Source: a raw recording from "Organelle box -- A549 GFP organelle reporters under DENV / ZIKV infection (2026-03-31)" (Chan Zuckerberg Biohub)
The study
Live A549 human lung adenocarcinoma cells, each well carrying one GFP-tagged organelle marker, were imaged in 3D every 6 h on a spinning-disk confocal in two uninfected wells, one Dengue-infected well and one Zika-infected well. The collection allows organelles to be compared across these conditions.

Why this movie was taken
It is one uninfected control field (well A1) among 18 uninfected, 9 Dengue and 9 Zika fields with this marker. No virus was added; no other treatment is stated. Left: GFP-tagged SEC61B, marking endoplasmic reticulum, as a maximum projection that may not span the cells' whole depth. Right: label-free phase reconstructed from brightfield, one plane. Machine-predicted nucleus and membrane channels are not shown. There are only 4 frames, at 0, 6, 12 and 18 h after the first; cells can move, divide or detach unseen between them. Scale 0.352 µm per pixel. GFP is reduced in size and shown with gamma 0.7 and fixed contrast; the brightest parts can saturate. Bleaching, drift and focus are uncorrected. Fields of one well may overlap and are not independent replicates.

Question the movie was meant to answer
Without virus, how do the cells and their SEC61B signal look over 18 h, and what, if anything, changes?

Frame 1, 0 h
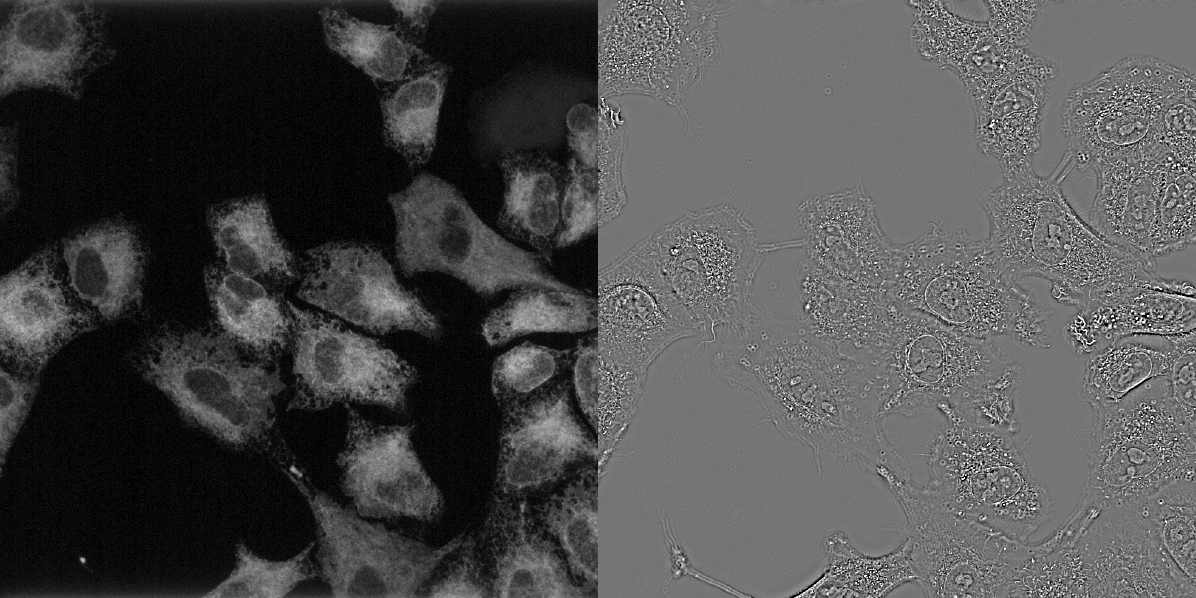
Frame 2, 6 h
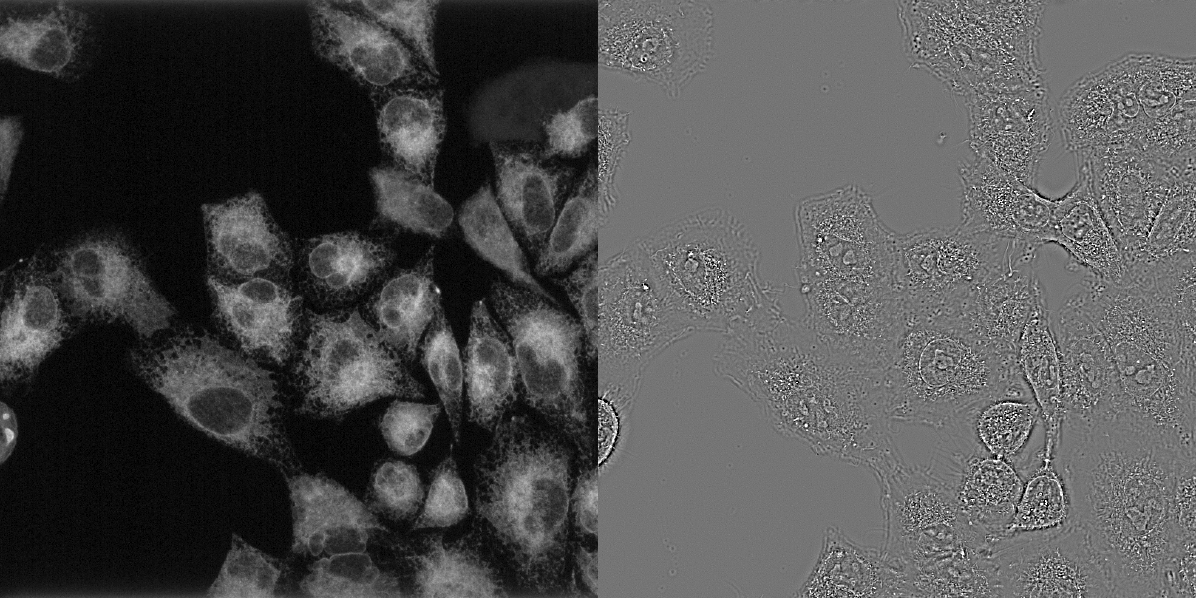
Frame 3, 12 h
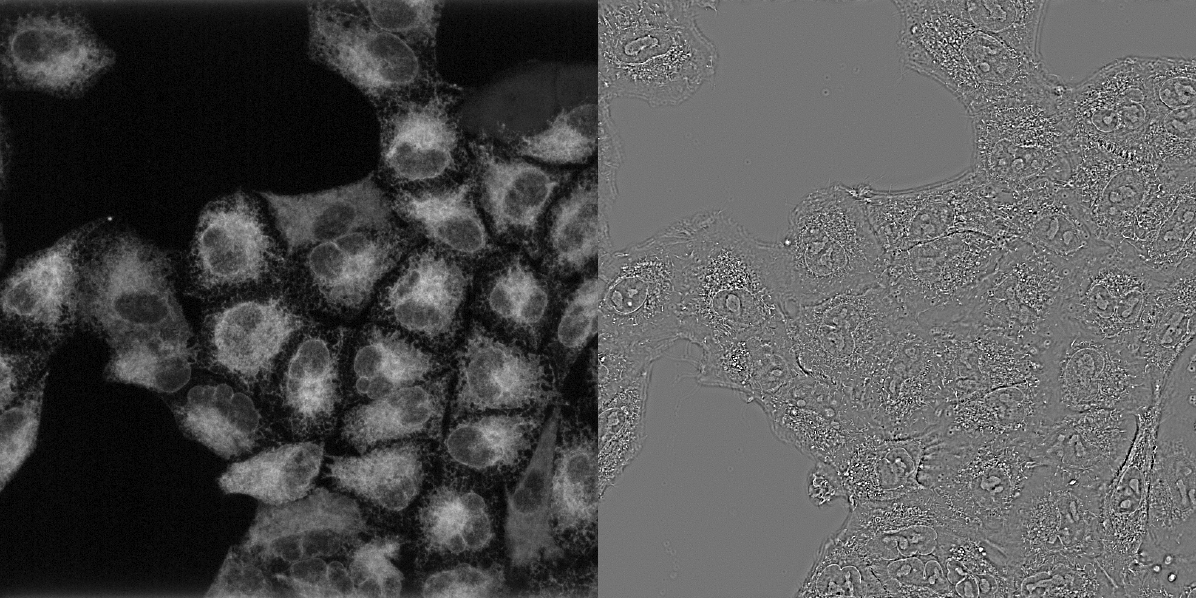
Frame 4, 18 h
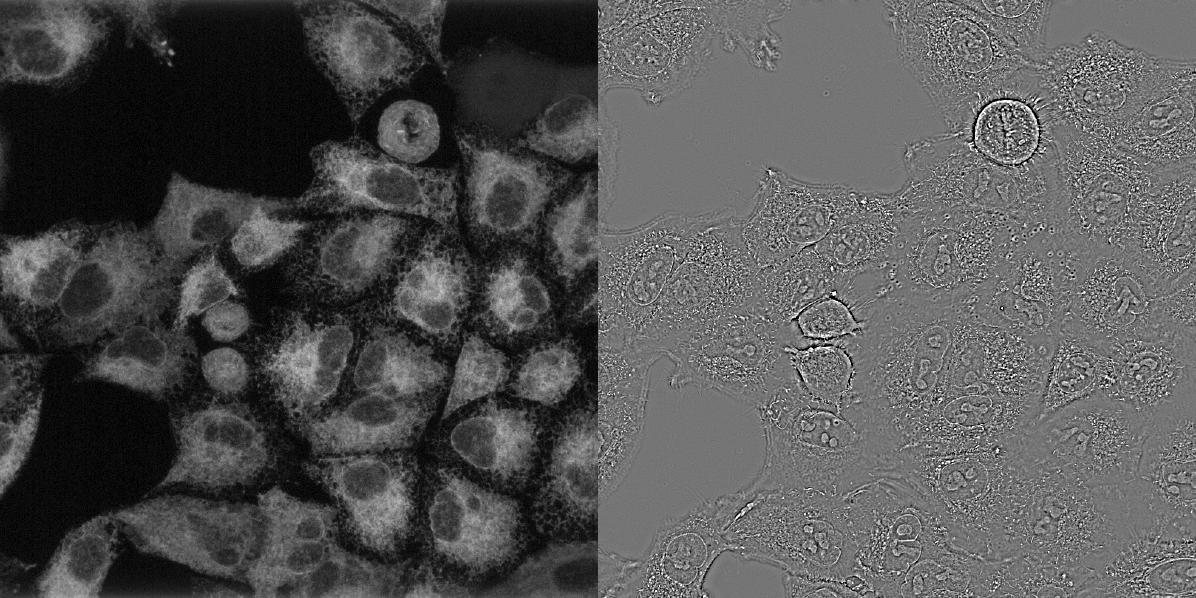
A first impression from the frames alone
A smooth SEC61B texture looks like a persistent, possibly heritable cell state. Seen in frames: some cells have even, dimmer SEC61B with a dark nucleus and little rim, dense juxtanuclear mass or mesh, beside sharply resolved neighbours in the same projection. One such cell at 0 h is replaced at 6 h by two smaller cells of matching texture that meet at a narrow neck, and the class is still present at 12 and 18 h. Sharp neighbours make a field-wide focus error unlikely, though a local height difference is possible. Inference: the cells may have sheet-rich or very dense ER, some mislocalised or cleaved GFP, or a different expression level of an ER-shaping protein, passed to both daughters. Inheritance rests on one probable pair across a 6 h gap.

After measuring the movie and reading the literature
A few cells have an evenly filled ER
In uninfected lung cancer cells, a few cells have an unusually even endoplasmic reticulum that fills them to the edge; in another well one such cell kept the look for 18 hours, and in two inferred divisions both daughters shared it, but these cells form the tail of a continuous range and inheritance was not tested.

Whether these cells have ER sheets, and whether they pass that on, could not be tested: there are no z slices, frames are 6 h apart, and the sister pairs were chosen by eye.

What is seen is simpler. Most A549 cells here have a bright ER mass beside the nucleus that thins into a peripheral mesh. A few look evenly filled with SEC61B up to the edge. In the main movie, whole-cell fine texture was 0.064-0.072 in 6 cell-frames labelled smooth, against a median of about 0.094 in 73 others, and coarse brightness was more even. These numbers describe labels made by eye. The cells sit at the end of a continuous range, 3 of 73 unlabelled cell-frames are as smooth, and near the nucleus main-movie smooth and reticular cells overlap. Dimness and dark nuclei hold in the main movie and reverse in well B1.

Persistence rests on one tracked cell. In uninfected2_2 (B1) it is recognisable in all four frames and ranks first, second and first in smoothness at 0, 12 and 18 h. Its smooth neighbour is replaced between 12 and 18 h by two smooth cells of about the same combined area. In the main movie the smooth cell at 0 h is replaced at 6 h by two cells joined at a neck in phase. In both inferred divisions the daughters differ less than about 96% of random pairs in their frame, but they also share place and shape. An isolated reticular cell that became two stayed textured, though its value drifted down.

The cause is open. The projection could contribute: about 0.8 px of blur mimics the disc difference, and phase contrast is slightly lower in smooth cells, although phase outlines are resolved and neighbours are sharp. Sheets and dense tubules look alike at this resolution. Free GFP is disfavoured in the main movie only. The leading cause is mechanical: PMC12527913, the nearest paper opened, finds sheet-like Sec61b ER at concave, contractile edges in MDCK cells. Here, curvature related to texture weakly in the expected direction in one movie, not at all in two and the opposite way in one, and that test separated known examples only partly.

No paper accompanies the record. Beyond the known variability of ER shape, what remains is one persistent cell and two matched pairs: a lead, not a demonstration. Dense lineage imaging with z slices, comparing separated sisters with shape- and position-matched neighbours, would decide it.

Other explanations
1. SHAPE, TENSION OR EDGE POSITION, about 45% as the cause and compatible with the description above. For: PMC12527913 reports sheet-like Sec61b ER at concave edges, also in spontaneous MDCK colonies, and more sheets when myosin is activated. By eye, not counted, several smooth cells lie on straight or slightly concave free edges with bright phase rims. Lower texture goes with larger area (rho -0.29 main, -0.53 B1). In B1 more concave edges are slightly smoother (rho -0.15, P=0.0007). Against: no relation in two movies (rho 0.03, 0.02) and the opposite sign in one (0.13, P=0.02). That test is weak: edge points are not independent, and hand-picked smooth and reticular edges overlap (0.045-0.071 vs 0.057-0.134). The 6 h pair is small.

2. HEIGHT, FOCUS OR INCOMPLETE PROJECTION, about 25%. For: unknown z range, slightly lower phase contrast, and about 0.8 px of blur suffices. Against: resolved phase outlines, sharp adjacent cells, 18 h persistence of one cell. A steady height difference would also persist.

3. FREE OR CLEAVED GFP, about 8%. It should enter the nucleus (established knowledge). Most main-movie smooth nuclei are dark, but in B1 they are not, reaching 0.96, so it is disfavoured in the main movie only. Overlying ER would also fill a nucleus in projection. The very dim uniform cells, with nucleus/cytoplasm near 1 in three of four frames, are a different group.

4. CELL-CYCLE STAGE, about 5%. Mitosis favours sheets (PMC5021524 abstract), but one cell stayed smooth for 18 h.

5. HERITABLE difference in an ER-shaping protein or tag level, about 10%. Fits two inferred pairs, untested. Low tag level alone does not fit, since B1 smooth cells are brighter.

Shares overlap because 1 and 5 are causes of the described layout.

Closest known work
Nearest opened: PMC12527913 (passages). Same: dense or sheet-like Sec61b ER in some cells of an epithelial sheet, including spontaneous MDCK colonies. Differs: attributed to edge curvature and force, mainly at the cell front; the passages read do not treat 18 h persistence or matched daughters. Left as new: one tracked A549 cell and two inferred sister pairs, a small and untested addition.
PMC8327139 (opened): NOMO1 overexpression imposes sheet morphology, by manipulation.
Abstract only: PMC6314542, apparent sheets can be dense tubules or contain nanoholes; PMC6742417, RTN4a and CLIMP-63 organise peripheral tubules; PMC5021524, tubules become sheets in mitosis; PMC13337110, symmetric ER partition at mitosis; PMC7708840, Zika reorganises ER.
No paper reporting sister-matched ER texture appeared in checks or 38; a title-and-abstract search can miss one.

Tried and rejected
- Two discrete classes: not supported, one-component fit preferred.
- Low expression as sole cause: B1 smooth cells are brighter.
- Saturation: none in the main movie.
- Free-edge curvature as sole cause: inconsistent across four movies, with only a partial positive control, so not excluded.
- Juxtanuclear discs: do not separate the main-movie cells.
- Free GFP: disfavoured by dark nuclei in the main movie, not in B1.
- Following the 6 h pair to the 12 h margin cell: not possible at this spacing.
- Segmentation: outlines are approximate where cells touch; some crowded cells were not seeded; B1 at 6 h was not scored. The dim-cell region at 6 h leaked into a neighbour and is not used.

